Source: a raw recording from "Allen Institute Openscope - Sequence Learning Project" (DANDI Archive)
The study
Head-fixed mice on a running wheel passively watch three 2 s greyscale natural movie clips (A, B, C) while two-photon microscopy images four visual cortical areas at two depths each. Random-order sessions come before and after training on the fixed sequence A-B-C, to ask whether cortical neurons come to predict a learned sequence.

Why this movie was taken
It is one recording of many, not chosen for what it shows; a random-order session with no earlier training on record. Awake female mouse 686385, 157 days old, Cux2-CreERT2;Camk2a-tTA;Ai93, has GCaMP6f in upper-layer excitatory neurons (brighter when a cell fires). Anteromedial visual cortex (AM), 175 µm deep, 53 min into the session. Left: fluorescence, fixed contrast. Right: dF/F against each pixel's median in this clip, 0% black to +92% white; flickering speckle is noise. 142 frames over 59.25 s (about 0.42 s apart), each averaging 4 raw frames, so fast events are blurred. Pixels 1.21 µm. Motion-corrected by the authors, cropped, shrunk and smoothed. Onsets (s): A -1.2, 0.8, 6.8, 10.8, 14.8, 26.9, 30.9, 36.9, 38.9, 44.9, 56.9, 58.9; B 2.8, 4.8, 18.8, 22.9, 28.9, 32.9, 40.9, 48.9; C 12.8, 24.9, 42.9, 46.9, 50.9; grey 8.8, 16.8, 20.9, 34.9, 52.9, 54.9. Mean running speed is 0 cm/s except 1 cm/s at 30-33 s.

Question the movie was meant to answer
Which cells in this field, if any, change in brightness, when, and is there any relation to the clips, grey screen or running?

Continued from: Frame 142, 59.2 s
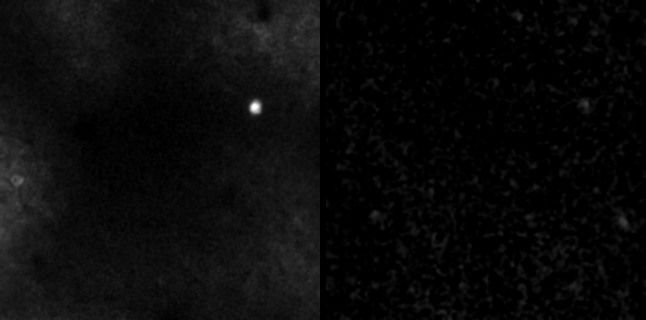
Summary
Layer 2/3 excitatory neurons in AM combine visual input with behavioural state; when they fire, calcium entry brightens GCaMP6f. Most of this field stayed quiet or fired briefly and weakly, though the dim centre may hide activity. One neuron dominated, with nine bursts: near 3.4-4.2 s, 13.4-14.3 s, 19.7-20.2 s, 33.2 s, 37.0 s, 41.2 s, 47.5 s, 48.7-49.2 s and 56.7-57.1 s. It also fired weakly at 26.9 s and 50.4-50.8 s. In most bursts calcium filled its dendrites, then left them within about a second. The soma cleared over several seconds, as at 15.5 s, when it was saturated without dendrites; raw signal fell for longer still. The small burst at 33.2 s was back at its median by 34.9 s. An upper-left neuron fired at 4.6, 6.7, 20.6, 24.8, 30.7, 34.9, 42.8 and 50.8 s. A left-edge neuron fired most strongly at 40.8 s, and several somata fired together at 48.7-49.6 s. By 59.2 s the field was nearly quiet.

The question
Largely answered for one cell. The upper-left neuron fired 1.5-2.0 s into all eight Bs (34.9 s shows one) and in the second half of none of the 22 other presentations seen. Its size varied about threefold. A fainter patch about 60 µm away, probably a second neuron, peaked about 0.4 s earlier in at least four Bs (24.4, 30.3, 34.5 and 42.4 s). A top-edge soma tended to brighten near stimulus switches, most clearly at B onset, but not every time. The strong neuron fired around the start of five of eight Bs, but also twice in C and near three A onsets, and it skipped many clips, so irregular firing fits better. The 49.2 s group began just before one B and did not recur. The soma beside the vessel fired in grey and in C, the left-edge neuron under every stimulus type. Running explains little, but one slow bout barely tests it. Nothing here tests sequence learning.

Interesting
1. The upper-left neuron fires about 1.8 s into B whatever follows, and usually before B ends. It may detect a late image feature or accumulate evidence through the clip; in mouse V1, neurons fire in sparse, well-timed episodes during natural movies (PMC8397750). I am confident in the timing and fairly confident in clip selectivity, from eight repeats. Presenting B cut short, reversed or shifted would separate feature from elapsed time.

2. The strong neuron's soma clears slowly, with a time constant near 2 s after big bursts, and its centre usually fills last. Indicator may have entered its nucleus, slowing clearance and perhaps making its firing abnormal. Epileptiform events were reported in 1 of 7 mice of this genotype (PMC5604087), but those are large population events, unlike single-cell bursts. The lag is clear; the cause is moderately likely at best. Nuclear counterstaining, or a nucleus-excluded indicator with electrical recording, would test this.

3. At 48.7-49.6 s scattered somata and the strong neuron fire in a staggered group, with diffuse signal that is probably neuropil. Because it starts before B, shared input or a brief arousal change is more likely than B itself. Confidence is low from one event. Faster imaging with pupil and face video across the session could test it.

